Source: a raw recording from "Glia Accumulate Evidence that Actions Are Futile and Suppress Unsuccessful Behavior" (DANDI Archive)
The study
The authors image calcium across the brain of paralysed larval zebrafish swimming fictively in virtual reality, to ask how the brain detects that actions are failing and switches between active and passive behaviour. Tail electrodes record swim commands; a forward-drifting grating prompts swimming. In closed loop each swim moves the grating backward; in open loop this feedback is withheld.

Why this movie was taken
It is one of many recordings of neurons or radial astrocytes (glia), and was not chosen for what it shows. Larva 20170111-1, 6 days old, GCaMP6f (brighter when calcium rises). The signal is taken as radial astrocytes from the labelling pattern, but the file names the channel as neurons. Light-sheet view from above, forebrain left, hindbrain right; mean of 4 mid-depth planes of 30, so depth is lost. Left panel: fluorescence. Right panel: dF/F against each pixel's 20th percentile in the clip, black 0 to white +44%. 150 frames, about 0.39 s apart, 0 to 57.38 s; no scale; motion and bleaching uncorrected. Open loop and forward drift throughout. Swim bouts: one at 9.1 s, six from 16.2 to 25.6 s, none detected afterwards. The excerpt was placed around a randomly chosen stop in swimming.

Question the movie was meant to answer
Does calcium in this population change around futile swimming and its stop, and if so where and when?

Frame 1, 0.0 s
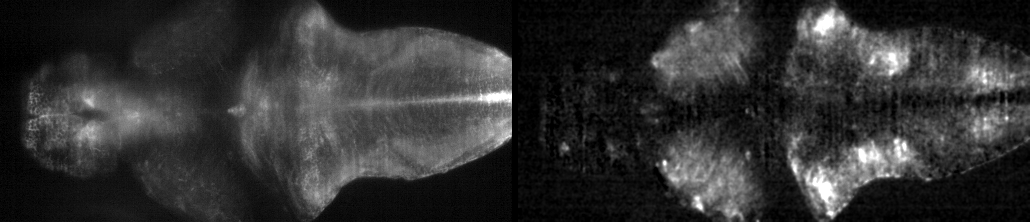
This larval brain's radial astrocytes probably carry the GCaMP6f signal, although the file labels the channel as neurons. These glia keep their somata near the ventricle and midline and send long processes to the pial surface; the bright hindbrain midline, fine transverse striations and dim tectum fit that anatomy. A neuron-labelled fish in the same dataset has a bright tectum and dark midline instead. Averaging planes blurs single cells, and some neuronal labelling cannot be excluded.

In other work on larval zebrafish, noradrenergic hindbrain neurons respond when swims bring no visual feedback. Noradrenaline then raises astrocyte calcium through α1-adrenergic receptors, and the glia recruit GABAergic neurons in the lateral medulla that suppress swimming (PMC12265949). Here forward drift urges the fish to swim while open loop makes every attempt futile, so the test is whether calcium builds with failed bouts and how it relates to the stop.

No bout has yet occurred in this clip, but calcium is already high. Paired lateral corners of the rostral hindbrain and the patches behind them stand about 30 to 35% above their own low level; the close-up resolves them into clumps and short streaks, probably groups of processes. Both tectal lobes are raised by even more, about 60%, though the display damps such dim tissue. Paired caudal patches flanking the midline are also active, while the medial hindbrain and forebrain are near baseline. Bleaching is too small to explain this, since quiet regions lose under 5% over the clip. The fish is probably carrying activity from events just before the clip, with spontaneous or visually driven signals as alternatives.

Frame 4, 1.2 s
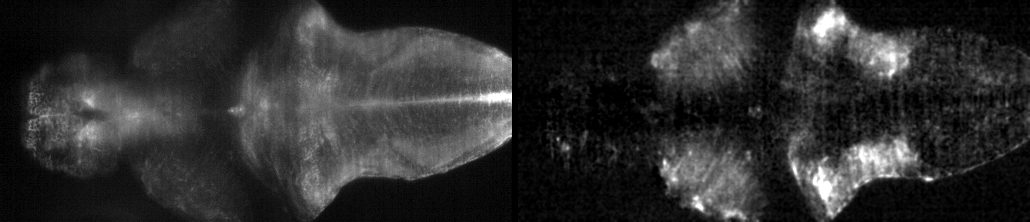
Calcium in the caudal hindbrain is being cleared within about a second. The paired patches flanking the midline fall sharply in the first 0.4 s, linger a little longer on one side, and are down to about a third of their starting signal by 1.2 s. Because both sides fall together, they probably lost a shared input, perhaps one tied to a bout or motor burst just before the clip, which these frames cannot confirm.

The lateral rostral patches hold over the same interval, as does the tectal signal. Bleaching alone would not erase one region so fast while sparing its neighbours, which excludes that explanation for the caudal patches. The two populations differ in kinetics. Astrocyte calcium usually outlasts such a brief decay, so the caudal signal may be neuronal, or a short event in fine glial processes, while the lateral signal better suits slow glial calcium or sustained visual drive. No swim has occurred, so futility has not yet been tested in this clip.

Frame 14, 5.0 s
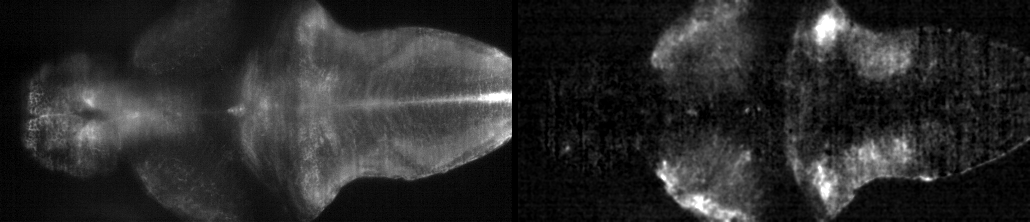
The lateral hindbrain is slowly clearing its calcium without a swim: the paired patches behind the rostral lateral corners hold until roughly 3 s, then dim together on both sides, losing about a third of their signal by 5 s. This decline over seconds is far slower than the earlier caudal drop and than GCaMP6f's own decay, so cytosolic calcium is probably staying high and being pumped away gradually, as in astrocytes recovering from an earlier event. Forward drift has not changed, which weakens steady visual drive as the explanation unless the cells adapt.

The rostral lateral corners differ between sides: one holds its level, while the other has begun to fall with the patches and has lost about a fifth. In the tectum, the interior fades on both sides while the outer rim holds and even rises slightly. That rim could be glial endfeet at the pial surface retaining calcium; the brain does not shift enough here for motion to mimic it. Such regional differences argue against bleaching. This quiet decline sets the pre-swim state against which the coming futile bouts can be judged.

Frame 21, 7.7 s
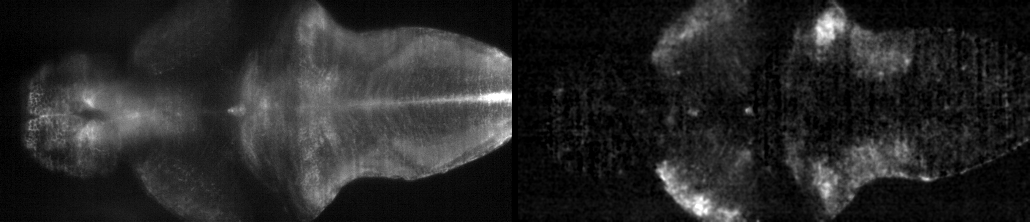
The lateral hindbrain keeps clearing calcium with no swim, and both rostral lateral corners are now in decline. The patches behind those corners fade gradually on both sides, and their brightest clumps and streaks sink into a dim, diffuse signal, as if the most active processes are returning toward the level of their neighbours. The corner that had begun to fall loses more, and the opposite one starts down only from about 6 s, so the regions seem to recover at different times rather than hold separate plateaus.

This smooth fall suits calcium being pumped out of the cytosol and into stores after an earlier drive has ended, though slowly declining neuronal firing could look similar. The tectal interior also sinks while the outer rim persists, more strongly on one side, so clearance remains regional. Calcium is therefore falling, not building, about 1.4 s before the first recorded bout; any rise after it would start from a declining baseline.

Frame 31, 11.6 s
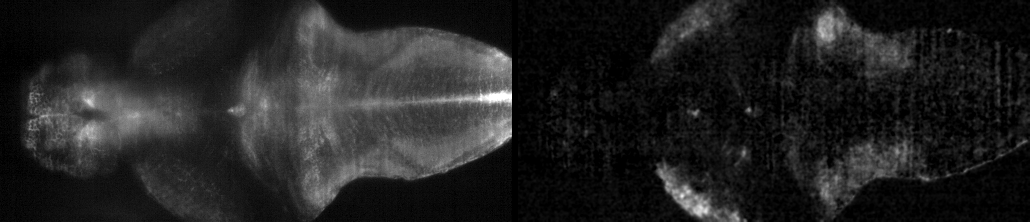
The first futile bout, at 9.1 s, is followed at once by a brief calcium pulse in the caudal hindbrain. The paired patches flanking the midline rise by about 5% on both sides at 9.2 s, stay up at 9.6 s and are back down by 10.4 s. The timing, symmetry and fast decay suggest motor-related neurons or their neuropil, or a short event in fine glial processes. The same place was active and clearing when the clip began, which makes a bout or motor burst just before the clip more likely.

The lateral hindbrain instead continues its slow recovery across the bout. The rostral corner on one side loses most of its bright core, the opposite corner stays higher, and the decline of the patches behind them levels off. The tectal interior sinks almost to baseline while its rim weakens but persists.

One failed swim therefore drives the caudal cells but does not visibly reverse the lateral decline within 2.5 s. This would fit glia that need repeated failures to accumulate noradrenergic drive, though a delayed response, or one masked by the falling signal, remains possible.

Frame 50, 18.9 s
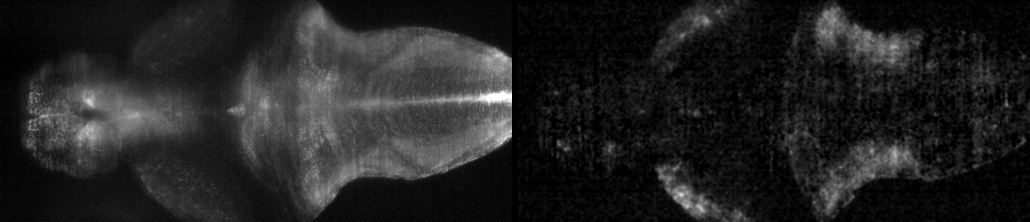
The caudal hindbrain gives a brief bilateral calcium pulse with each bout as the new series begins. Paired patches flanking the midline are quiet at 16.2 s, bright at 16.6 s and nearly gone by 17.7 s, then pulse again at 18.1 s and fade by 18.9 s. This speed suits motor-related neurons or their neuropil better than a slow glial wave, although fast events in fine glial processes remain possible. The match in place and decay strengthens the earlier guess that a bout preceded the clip.

The lateral hindbrain behaves differently. The patches behind the rostral corners have sunk to their lowest level by 16 s, then brighten gradually on both sides through 18.9 s, ending their decline. A paramedial patch in the rostral hindbrain, mainly on one side, also starts to rise with the second pulse. A slower rise that does not reset with the caudal pulses would fit glial calcium beginning to build as noradrenergic drive accumulates over failed bouts, though the gain is still small. The tectal rim shows no comparable rise, so the increase is regional.

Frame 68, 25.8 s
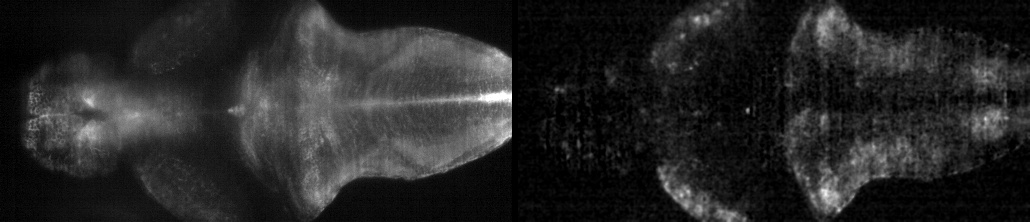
The lateral hindbrain builds calcium through the futile series while the caudal hindbrain pulses with the bouts. The caudal patches flanking the midline brighten on both sides at 20.0, 21.6, 23.1 and 25.8 s. With the two earlier pulses this makes six, matching the six recorded bouts, and the last comes about 0.2 s after the final bout, so these cells probably follow individual swim commands. Fast clearance whenever bouts are spaced out favours motor-related neurons or neuropil, though fast glial microdomains remain possible.

The lateral signal does not reset between pulses. One rostral corner climbs from about 11 to 20% between 19.6 and 25.8 s, and the paramedial rostral patch on the same side rises from about 6 to 9%; the opposite corner gains less and levels off. The patches behind the corners rise until about 22 to 24 s and then hold or slip. This step-by-step build-up fits glial calcium integrating noradrenergic drive, and other similarly labelled fish in the dataset also build lateral calcium across futile bouts. Sustained neuronal firing could look the same. The last bout is over, so whether this signal now grows or fades is the key test.

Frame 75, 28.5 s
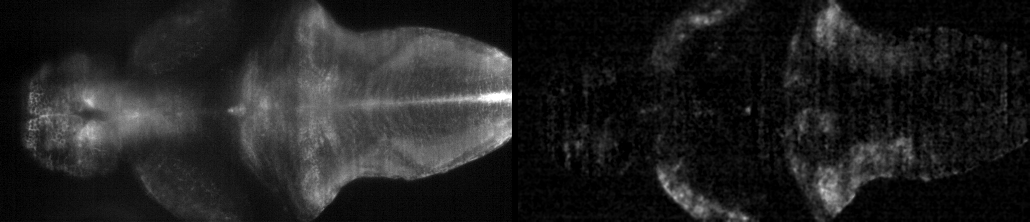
The hindbrain separates the two signals again once swimming ends. The caudal patches flanking the midline fade over about 0.8 s, faint by 26.6 s and gone by 27.0 s, and do not return while no bouts are recorded. That silence strengthens the link to swim commands and fits GCaMP6f decay after a short burst of motor-related activity.

The lateral hindbrain outlasts the last bout. Calcium in the rostral corners stays close to its peak, reached at about 26.2 s on the more active side, while the patches behind them lose roughly a quarter by 28.1 s and the paramedial rostral patch sinks by about a third. Calcium therefore lingers after the motor drive has gone, as expected for glia with slow clearance, though persistent neuronal firing remains possible. The build-up ends near the stop with no further surge. In other similarly labelled fish of the dataset, lateral calcium often went on rising for some seconds after the last bout, so the response here is weaker or ends sooner. The tectal rim persists with little change, so it is not tied to individual bouts.

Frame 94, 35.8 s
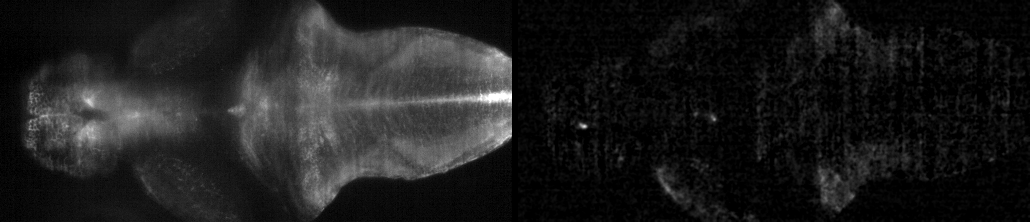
The lateral hindbrain now clears the calcium left from the futile series. The patches behind the rostral corners, already lower than at the stop, decline little until about 30.8 s, then sink steadily to about 4% above baseline by 35 s. The corners hold longer, halve only by about 34 to 35 s and remain higher at 35.8 s, while the paramedial patch in the rostral hindbrain is nearly gone. This slow fall over several seconds on both sides repeats the pre-swim decline, fitting glial calcium being pumped away once drive ends, though waning neuronal firing remains possible.

The fish still does not swim, so high calcium in these planes is apparently not needed to sustain the pause; any downstream suppression could outlast it or lie elsewhere. A compact forebrain spot, strong from 30.4 s, and another near the midbrain midline, strong from about 33 s, are probably individual cells active independently. The tectal rim also loses more than half of its remaining signal, too much for bleaching alone, so it too is probably clearing calcium.

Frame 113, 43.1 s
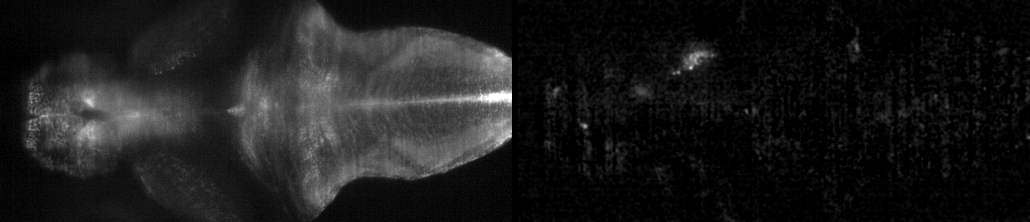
One tectal lobe fires a local calcium event while the hindbrain completes its recovery. The signal appears at about 38.9 s, builds to a peak at 41.6 s, and has fallen to half by 43.1 s. It combines bright dots along the lobe's medial side with a diffuse cloud lateral to them, suggesting a group of periventricular neurons and their neuropil. In other work, tectal neurons fire in compact assemblies without any stimulus, even after removal of the eyes (PMC6021757); the steady drift and one-sided onset make a spontaneous burst plausible. Radial glia also have medial somata and lateral processes, and the labelling looks glial overall, so a local glial event remains possible, although the clustered dots weaken that reading. A fainter diffuse patch nearer the midline, probably diencephalic, rises from about 40.8 s and is strongest at 43.1 s, though a link is only a guess.

The rostral hindbrain corners and the opposite tectal rim fall nearly to baseline by 42.0 s. No swim accompanies the burst, and it does not spread to the hindbrain, so it probably has little to do with futility or the stop.

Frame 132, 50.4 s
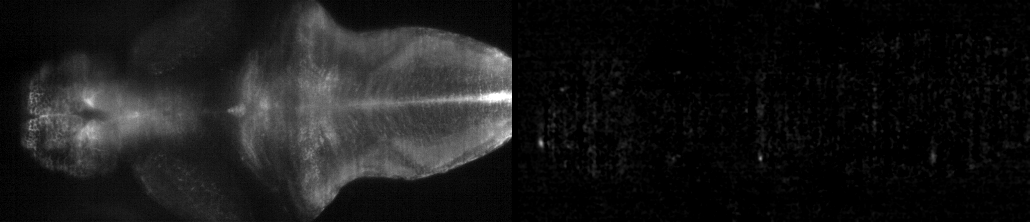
The tectal burst ends quickly, and the hindbrain stays quiet about 25 s after the last bout. Calcium in the active tectal group falls from about half its peak at 43.1 s to a tenth by 44.3 s. Clearance over one to two seconds suits neurons and their neuropil better than a slow glial wave, without excluding a brief local glial event.

The lobe then shows only weaker, local activity: medial dots and a faint cloud return at 47.0 s, and a diffuse patch farther lateral and caudal appears at 48.1 s, fading by 49.3 s. Small tectal assemblies are probably firing spontaneously. The probable diencephalic patch fades and faintly returns with the tectal group, which modestly supports a link.

The lateral hindbrain shows no renewed rise, so the pause continues without raised calcium there in these planes. Its baseline is set from the lowest part of this same clip, so a small steady elevation would not show. One small spot at the rostral hindbrain edge, visible from about 48 s and brightest at 50.4 s, and another at the rostral edge of the forebrain, lit from about 49.7 s, are probably single active cells.

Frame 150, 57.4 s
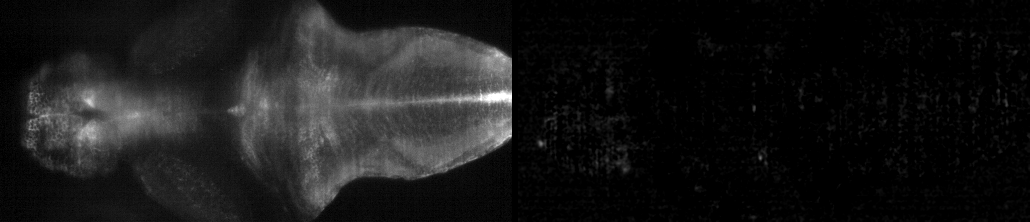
The hindbrain stays near its low baseline to the end of the clip, about 32 s after the last bout, and the fish still does not swim. The lateral hindbrain shows no renewed build-up: a faint paired brightening at 55.1 s lasts a single frame, too brief for GCaMP6f decay, so it is probably imaging flicker rather than calcium. The caudal patches do not pulse, which again fits cells tied to swim commands.

A compact spot at the rostral edge of the forebrain is brightest around 52 to 54 s and, though weaker, is still lit at 57.4 s, and the spot at the rostral hindbrain edge also stays active; each is probably one cell firing independently. Faint tectal flecks come and go without another burst.

Overall, this clip shows brief caudal pulses with every bout and a lateral signal that builds over the failed series, outlasts it and then clears, with no surge at the stop. Noradrenaline-driven glia could produce the lateral signal; neurons could too. Continued passivity here does not need raised calcium in these planes, although a small steady elevation would not show.

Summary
In other work on larval zebrafish, failed swims activate noradrenergic neurons, noradrenaline raises calcium in radial astrocytes, and these glia recruit neurons that suppress swimming (PMC12265949). Here the labelling looks glial, and the hindbrain shows two calcium signals whose cellular source is not proven.

The clip opens with the lateral rostral hindbrain about 30 to 35% and both tectal lobes about 60% above their low level. Both decline over roughly the first 12 s, and the single futile bout at 9.1 s does not reverse this. During the six-bout series lateral hindbrain calcium builds again, to about half its opening level. One rostral corner climbs steadily to a peak at about 26.2 s, just after the last bout at 25.6 s, while the patches behind the corners level off from about 22 to 24 s. The patches then decline first and the corners later, halving by about 33 to 35 s.

The caudal hindbrain instead gives seven brief paired pulses, at 9.2, 16.6, 18.1, 20.0, 21.6, 23.1 and 25.8 s, matching the seven recorded bouts. It is silent once swimming stops.

The tectal interior is near baseline by about 12 s and the rim fades gradually; one lobe fires a local burst from about 39 to 44 s. By 57.4 s the hindbrain is near its low level, and the fish remains passive.

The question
Yes for whether, where and when; not for cause. Calcium changes around futile swimming in two ways. Caudal pulses accompany every bout and end with the last one. A lateral rostral signal, with a one-sided paramedial patch, builds over the failed series (about 16 to 26 s), outlasts it, and clears while the fish stays passive. It does not surge at the stop, whereas in three other similarly labelled fish most lateral regions peaked 0.5 to 7 s after the last bout.

The movie cannot show that futility caused either signal, because it has no closed-loop comparison, and it contains only one series and one stop. The lateral calcium at 0.0 s is about twice as high and has no recorded cause. Uncertain cell identity and four averaged planes leave a role for glia in the stop untested; bleaching, under 5% in quiet regions, is too small to produce the main changes.

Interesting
1. The paired caudal patches pulse once per bout and clear within about a second. They could be motor-related neurons or neuropil, or fast microdomains in fine glial processes. I am confident of the link to bouts, but less of the cell type. Separate neuronal and glial indicators, aligned to tail recordings, would test this.

2. The lateral hindbrain builds over the bout series and declines bilaterally over several seconds twice, before the first bout and again after the series. The opening state, with tectum and lateral hindbrain high and caudal patches fading, resembles another fish of the dataset just after a futile series, so it is probably the aftermath of swimming before the clip. Slow glial clearance after noradrenergic drive could produce both declines, as could waning neuronal firing. I am confident of the pattern, and moderately unsure of its cause. Blocking α1-adrenergic receptors and comparing open with closed loop would test noradrenergic drive and futility.

3. One tectal lobe fires as clustered medial dots with a lateral cloud, without swimming or hindbrain spread, probably as a spontaneous neuronal assembly. I am moderately confident, and a link to the faint probable diencephalic patch is only a guess. Nuclear-localised neuronal GCaMP, recorded with and without visual input, would test it.

